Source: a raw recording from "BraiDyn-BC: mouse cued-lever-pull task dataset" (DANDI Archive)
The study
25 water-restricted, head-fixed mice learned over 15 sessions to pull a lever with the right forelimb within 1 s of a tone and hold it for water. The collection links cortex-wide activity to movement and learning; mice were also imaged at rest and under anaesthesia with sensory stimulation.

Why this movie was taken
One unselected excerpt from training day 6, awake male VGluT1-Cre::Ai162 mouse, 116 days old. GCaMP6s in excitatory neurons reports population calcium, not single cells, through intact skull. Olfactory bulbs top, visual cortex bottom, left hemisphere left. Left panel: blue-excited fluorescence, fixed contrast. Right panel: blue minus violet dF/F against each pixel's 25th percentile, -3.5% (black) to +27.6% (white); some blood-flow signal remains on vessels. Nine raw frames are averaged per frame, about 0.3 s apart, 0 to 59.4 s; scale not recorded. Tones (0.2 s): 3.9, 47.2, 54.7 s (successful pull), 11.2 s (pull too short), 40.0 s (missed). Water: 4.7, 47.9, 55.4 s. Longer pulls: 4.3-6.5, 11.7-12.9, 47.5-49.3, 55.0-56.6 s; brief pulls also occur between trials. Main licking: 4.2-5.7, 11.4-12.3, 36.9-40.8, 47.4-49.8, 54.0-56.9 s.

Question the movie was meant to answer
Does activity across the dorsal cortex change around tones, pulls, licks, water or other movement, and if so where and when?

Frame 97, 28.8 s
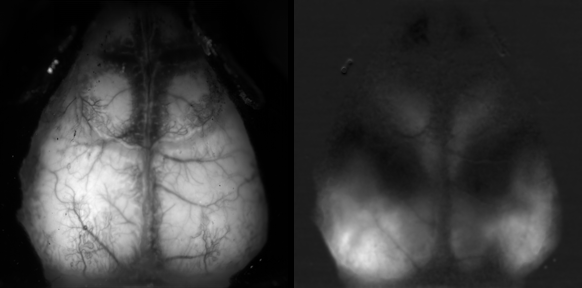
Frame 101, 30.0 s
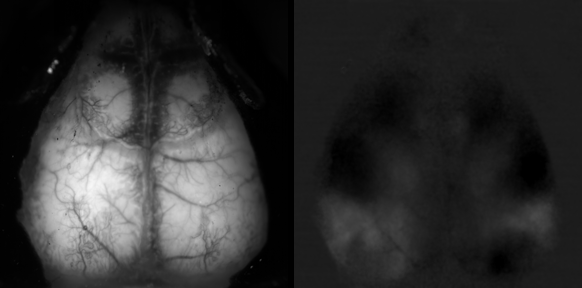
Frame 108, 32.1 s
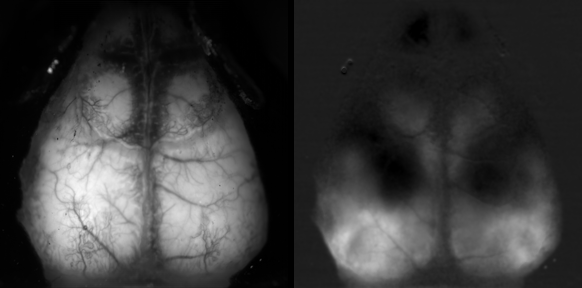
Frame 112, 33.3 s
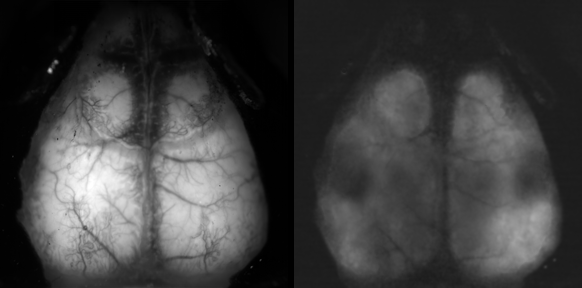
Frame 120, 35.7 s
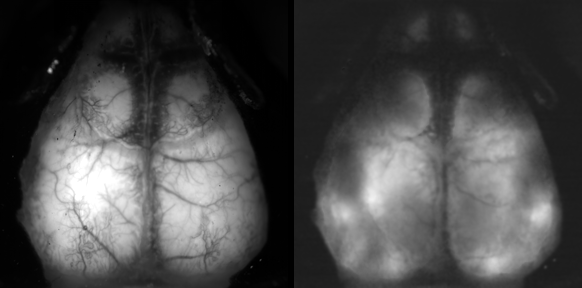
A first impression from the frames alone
Both untriggered posterior bursts end in an uncued lever pull, so they may belong to a self-initiated movement cycle. Frames: visual and posterolateral calcium surges at 28.8-29.1 s and again at 31.5-32.4 s with nearly the same map. By 33.3 s activity has moved to frontal cortex. Log: brief pulls follow at 29.3 s and 32.9 s, about 0.5 s and 1.4 s after the two onsets. The brief pulls from 18.0 to 32.9 s are themselves spaced about 2-4 s apart, so the roughly 3 s burst spacing could follow that rhythm. The notes treat the bursts as independent of the task because similar bursts occur at rest. A compatible alternative is that a spontaneous posterior-retrosplenial-medial frontal event raises the chance of starting a pull. Against this, the bursts at 38.4 and 39.9 s have no pull soon after, and two cases could be chance.

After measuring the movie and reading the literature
Rear-cortex bursts before pulls: unproven, absent at rest
Two sudden flashes of activity at the back of a mouse's cortex came shortly before small unprompted lever pulls, but the same mouse at rest made mostly pull-free flashes, and whether flashes precede pulls during the task itself cannot be settled from these one-minute clips.

The first reader saw two bilateral activations of visual, retrosplenial and medial frontal cortex, each followed by a small uncued pull, and suggested that such events belong to a self-initiated movement cycle. The test that would settle this, complete sessions with continuous movement records, could not be run.

The events are real, 2 of 2: visual cortex jumps by 12-20 % within 0.3-0.6 s at 28.8 s and climbs again from 31.5 s, with nearly identical maps (r = 0.97), in raw fluorescence as well. Pulls follow the onsets by 0.5 and 1.4 s. The first pull falls at the burst's peak, and 0.3 s averaging cannot order close events.

At rest the general claim fails. In two rest movies of this mouse the same map recurs, mostly with no pull: 3 of 12 bursts had a pull within 2 s, against 4.2 expected. One train lies in a pull-free gap of almost 11 s, with spacing of about 1.2-3.0 s, so pulling is not needed to space bursts. Nor do pulls need bursts: 2 of 10 uncued pulls here had one. Without a detector, pre-pull posterior activity is at chance, while post-pull responses are clear. In this pull run a random time has a 50 % chance of a pull within 1.4 s.

In the task the evidence is unsettled, and partly against coincidence. In four task movies 5 of 8 template bursts were followed within 1.5 s (p = 0.069); with a regional criterion 6 of 10, 6 of 7 and 5 of 6 at rising thresholds (p = 0.14, 0.012, 0.026). In another mouse, rec_16130698, three of three clear bursts came 0.1-0.4 s before pulls. But these tests are post hoc and uncorrected and include the two discovery events; without that movie the result is 4 of 5 (p = 0.115 at 1.5 s), mostly one mouse. Burst 50.4 s here and 48.9 s in rec_16130940 were followed by no pull for 4.6 and 10 s.

I favour a spontaneous motif with coincidental pulls (about 65 %) over coupling confined to task engagement (about 25 %). Which event leads, whether sub-threshold movement has already begun, and whether low arousal underlies both are untested. The frontal rise at 33.3 s is probably the usual post-pull response (inference).

The parts of the source paper I read do not analyse these bursts. The nearest opened work, PMC12871110, already describes visual and retrosplenial motifs and parietal-retrosplenial motifs related to later movement; PMC9671502 finds visual cortex informative only late before self-initiated pulls. What is left as new is an unproven task-rest difference, worth testing in full sessions.

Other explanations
- Task-dependent coupling, burst before or at uncued pulls only when the mouse is engaged, about 25 %. For: 6 of 7 larger task bursts within 1.5 s, p = 0.012. Against: without the discovery movie 4 of 5, p = 0.026 / 0.115 / 0.22 at 1 / 1.5 / 2 s; 3 of 4 from one mouse; one hit (rec_16130821, 44.7 s) has weak map match (r = 0.64); rec_16130940's burst at 48.9 s has no later pull in 10 s; at 6 % nothing is significant. Requiring a lag of 0.3 s or more leaves 3 of 5 template bursts (expected 1.8, p = 0.26).
- Burst is the start of the movement itself: pulls are logged only above 1 mm, so lags of 0.1-0.5 s could be sub-threshold movement. Not testable; a sub-case of the coupling above. Against it as a general account: pull-free rest bursts, though unlogged small movements cannot be ruled out there.
- General burst-drives-pull link, about 5 %. Against: rest counts below chance.
- Pull rhythm paces bursts, about 2 %. Against: rest train spacing 1.2-3.0 s by detector, 1.8-2.4 s by eye, without pulls.
- Low arousal as shared state (compatible with any of these): load 0.6 and 0.2 at the two bursts against median 0.95; load-rank p = 0.08-0.36 in the same mouse, 0.05-0.31 in all. No EEG; pupil not supplied here.
- Light leak or visual input, about 2 %: darkness and eye shield, flat background.
- Artefact or aberrant events, about 3 %: slight edge artefact at the bright spot (0.3 % against 20 %); the paper reports no aberrant events.

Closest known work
Nearest, opened: PMC12871110 (passages). Same: recurring widefield motifs in mice, including localized retrosplenial and visual bursts; parietal/retrosplenial motifs correlate with movement 1 s later (r about 0.1). Differs: spontaneous forepaw movement, no lever, no task-rest comparison.
- PMC9671502 (passages): widefield GCaMP before self-initiated lever pulls. Same: uncued pulls, dorsal cortex; oscillations said to be likely enforced by recent repeated pulls. Differs: no discrete posterior burst; visual cortex decodes pulls latest, limb cortex earliest.
- PMC13738511 (abstract only): a resting rotational mode whose phase at the cue predicts a lever pull; cued, not burst events.
- PMC9653484 (passages): occipital-retrosplenial events with low sensorimotor activity in REM, transient in NREM; wake has more of the opposite pattern. Sleep state unmeasured here.
- PMC9876570, PMC7096182 (search abstracts only): retrosplenial activity around hippocampal ripples; untested here.
Left as new: only an unproven possibility that discrete visual-retrosplenial-medial frontal bursts precede uncued pulls in task but not at rest.

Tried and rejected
- My first conclusion, that no link exists anywhere, was withdrawn: it pooled task with rest.
- General burst-pull coupling: not seen in same-mouse movies at three thresholds and three windows; power was 0.85 for coupling of 60 % of bursts, 0.46 for 40 %, so weaker coupling is open.
- Bursts as an after-effect of pulls: no excess in the 1.5-2 s after pulls (e.g. same mouse 2 of 15, expected 5.6). Threshold-free post-pull visual rise is borderline (p = 0.10; 0.067 without main).
- Bursts at 38.4 and 39.9 s, dropped by the template cutoff (r = 0.61, 0.70): adding them gives same mouse 5 of 17 (6.3 expected) and task 5 of 10 within 1.5 s (p = 0.20).
- Processing: blue fluorescence alone shows the bursts, so subtraction did not make them. Nine-frame averaging limits order to 0.3 s, so lags of 0.1-0.4 s are not secure sequences; two hits have 0.1 s lag. The choice of one 1-min excerpt could by itself produce two of two.
- Weak points: hand alignment of other mice; some onsets differ by 0.6 s between detector and eye (23.1/23.7, 52.5/53.1 s); bursts near clip end have truncated follow-up.

